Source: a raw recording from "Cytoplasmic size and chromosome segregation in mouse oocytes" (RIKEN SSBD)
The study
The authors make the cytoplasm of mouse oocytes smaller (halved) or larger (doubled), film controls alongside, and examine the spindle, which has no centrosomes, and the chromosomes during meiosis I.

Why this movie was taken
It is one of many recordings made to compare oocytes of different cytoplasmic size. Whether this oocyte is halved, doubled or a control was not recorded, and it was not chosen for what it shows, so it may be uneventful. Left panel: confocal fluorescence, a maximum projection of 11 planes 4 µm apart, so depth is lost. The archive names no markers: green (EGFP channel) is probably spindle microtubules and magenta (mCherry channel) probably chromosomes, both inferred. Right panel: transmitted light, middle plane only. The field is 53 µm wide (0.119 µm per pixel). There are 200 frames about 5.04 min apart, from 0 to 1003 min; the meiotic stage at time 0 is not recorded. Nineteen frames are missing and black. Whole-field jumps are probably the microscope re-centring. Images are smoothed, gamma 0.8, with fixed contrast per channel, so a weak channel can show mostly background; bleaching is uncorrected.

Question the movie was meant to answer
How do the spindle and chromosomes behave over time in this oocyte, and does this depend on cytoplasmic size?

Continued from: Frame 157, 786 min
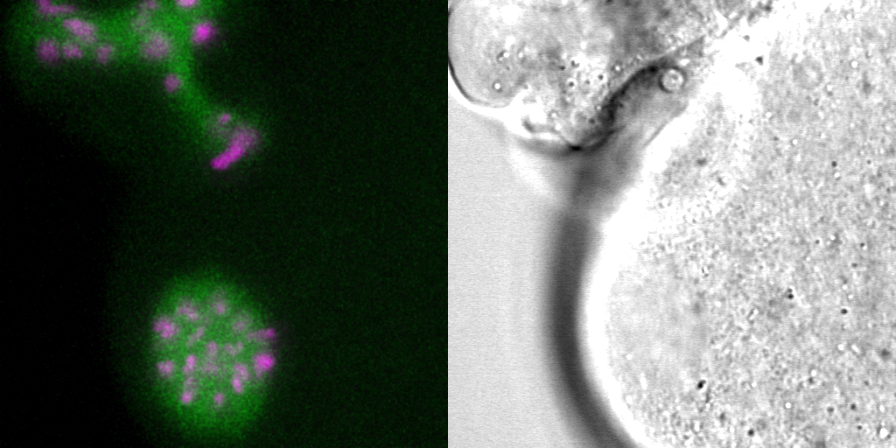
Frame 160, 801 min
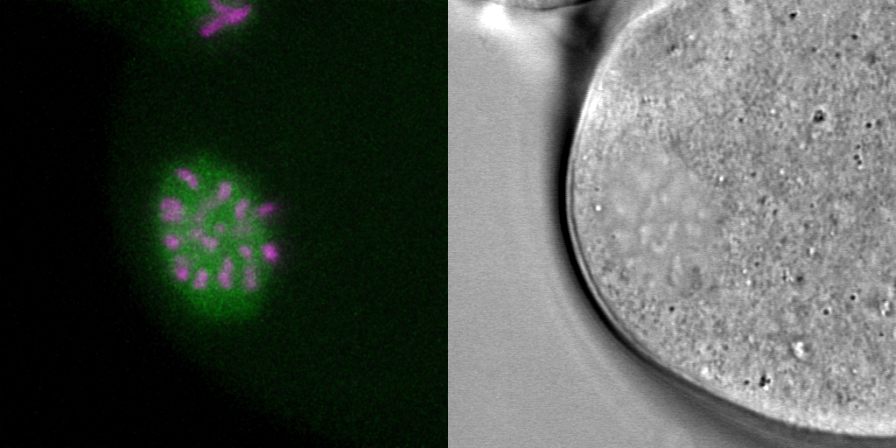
The oocyte keeps its meiosis II chromosomes in the nearly face-on plate, with no anaphase, consistent with continuing metaphase II arrest. The condensed bodies still fill a disc about 14 µm across, many arranged around its rim. By 801 min many appear together in the single transmitted-light plane, inside a granule-poor zone beside the cortex. This makes scattering along the spindle axis unlikely and strengthens the face-on reading. The axis would then run largely through the image depth, and so probably parallel to the adjacent cortex, as is usual for mouse metaphase II. The probable microtubule array extends farther beyond the chromosomes on the side away from the lobe, so some tilt remains.

In the part of the lobe still visible, the chromosome bar becomes forked by 791 min and stays so, perhaps as clustered chromosomes shift or turn on a poorly organised array. It projects over the oocyte's margin, which looks smoothly rounded there; overlap at another depth is therefore plausible, but abscission remains unproven.

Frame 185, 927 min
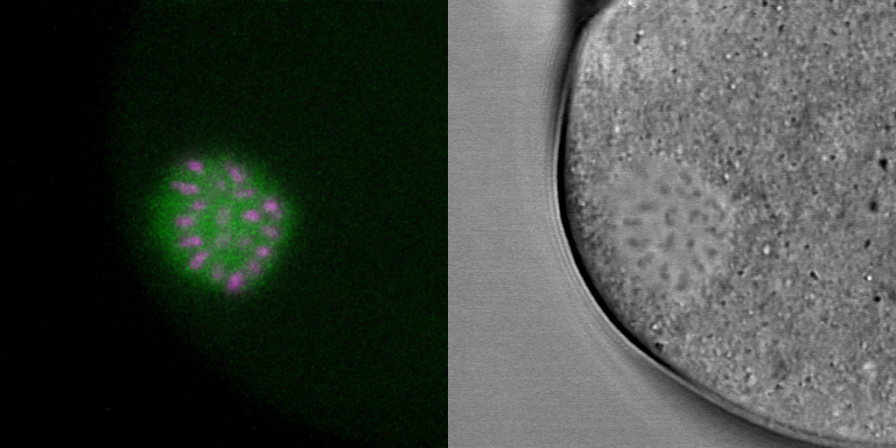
The oocyte stays arrested at metaphase II, and its spindle has turned so that the plate lies almost flat in the image plane. At 907 min the chromosomes nearest the cortex look dark in transmitted light and those farther in look pale, as expected of a tilted plate crossing focus. By 927 min about 20 dark bodies appear together in a disc roughly 13–15 µm across. The probable microtubule array is now nearly round, about 17 µm wide, and more evenly centred on them, so the tilt noted at 801 min has largely gone. Spindle or whole-oocyte rotation could explain this.

A face-on view could hide sister separation, but the roughly unchanged count, in one plane, argues against anaphase nearly four hours after the plate first formed. Emi2-restrained APC/C is the likely cause. The chromosomes stay about 4–7 µm from the cortex without steady drift; in other mouse oocytes, actin-driven streaming holds the spindle there.

The lobe's forked chromosomes become a shorter two-lobed clump at 822 min, then leave the field, so abscission stays unresolved.

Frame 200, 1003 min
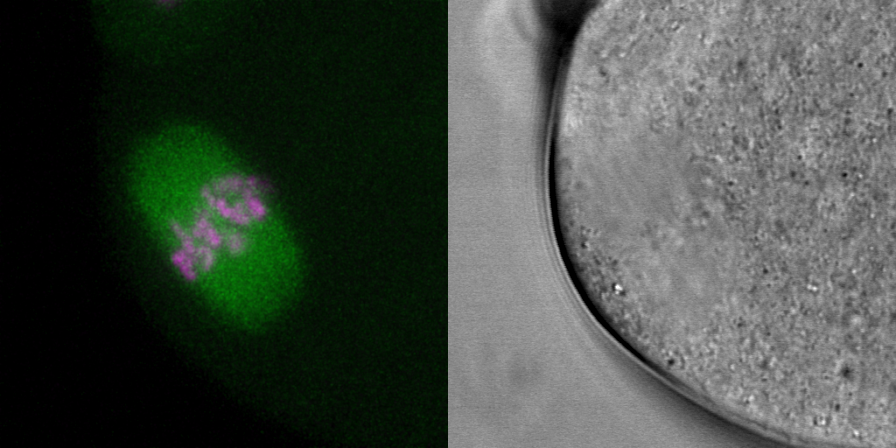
The oocyte ends the recording still arrested at metaphase II, and its spindle has swung from end-on to nearly side-on. The turn is under way by 937 min and mostly done by 968 min. By 1003 min the probable microtubule marker shows a blunt-ended barrel about 26 by 15 µm, and the disc of chromosomes has become a slightly ragged equatorial band about 14 by 7 µm. This confirms the face-on plate reading and argues against the hidden sister separation that end-on views could not exclude. The single band, with no polar sets about five hours after the plate formed, fits Emi2-restrained APC/C.

The barrel lies parallel to the nearby cortex, as inferred at 801 min. It is longer than the 21 µm at 696 min, through real elongation or because it was foreshortened then. Whole-oocyte rotation probably contributed to the turn, since signal probably from the lobe's array reappears beyond the cleft; independent spindle rotation remains possible. Abscission and the effect of cytoplasmic size stay unresolved.

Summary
The mouse oocyte left prophase I arrest and lost its nucleus between 121 and 126 min, probably as CDK1 activity rose. Without centrosomes, it built a microtubule array among its chromosomes from 136 min that was elongated by 161 min, probably through Ran-GTP and MTOC nucleation. Bivalents formed an equatorial belt by 292–312 min, scattered at 328–373 min, and regrouped by 393 min. The tidy plate at 489 min loosened again at 504–514 min. Homologues separated between 549 and 554 min, about seven hours after nuclear loss, as expected once separase cuts arm cohesin.

Two cortical bulges rose beside the anaphase spindle; one was taken back into the oocyte and the other became a large lobe, probably the first polar body. A furrow squeezed the central spindle to a waist 3–4 µm wide by 630–640 min. The oocyte re-entered meiosis without a visible nucleus: its chromosomes scattered by 660 min and formed a meiosis II plate by 696–701 min. No further segregation is seen through 1003 min, consistent with Emi2-dependent metaphase II arrest. Abscission was never shown.

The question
The movie answers the question partly. It shows clearly how this oocyte's spindle and chromosomes behaved: elongation before alignment (161–312 min), unstable alignment (328–514 min), homologue separation (549–570 min), central-spindle constriction (590–640 min), and a meiosis II plate held to the end (701–1003 min).

It does not answer whether cytoplasmic size matters. The size class is unrecorded and the whole oocyte never fits the field. Three other recordings of the set went from nuclear loss to anaphase I in about 8 to 10 h, against 7 h here, but their size classes are unrecorded too, so the difference cannot be tied to cytoplasm. Depth loss also hides kinetochore attachments and possible small lagging chromosomes. The unstable alignment, with anaphase following soon after, would fit a weak checkpoint in a large cytoplasm, but unclassified oocytes cannot support that.

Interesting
1. Anaphase followed recent misalignment. Bivalents spread over about 16 µm at 514 min, yet homologues had split by 554 min, so checkpoint restraint may have been weak or already lifted. A tilted plate could add to that spread. Timing is clear; cause is uncertain. Imaging Mad2 and securin, with Mps1 or Aurora inhibition, would test this; chromosome counts would reveal errors.

2. The lobe stayed M-phase-like but formed a branched array (731–786 min) while the oocyte built a bipolar spindle. In another recording of the set, a smaller polar body also formed a curved, disordered array beside a bipolar oocyte spindle, so the disorder may be common in first polar bodies rather than a result of this lobe's size. Lack of MTOCs or pole-focusing factors is a guess. Three-dimensional imaging of pericentrin and NuMA, or cytoplasm injection, would test this. The large lobe may reflect division from a near-parallel spindle; controlling spindle position would test that.

3. Meiosis II alignment took about 35–40 min after scattering, versus hours in meiosis I, on a shorter spindle (22–26 versus roughly 30–40 µm). Other mouse oocytes show the same contrast, linked to spindle factors such as Prc1, HSET and Kif11 that rise by meiosis II [PMC7253481]. Inherited microtubules or simpler dyad attachments could add to it. Speed is well supported; cause is not. Transient cold or nocodazole depolymerisation at 645 min would test inheritance.

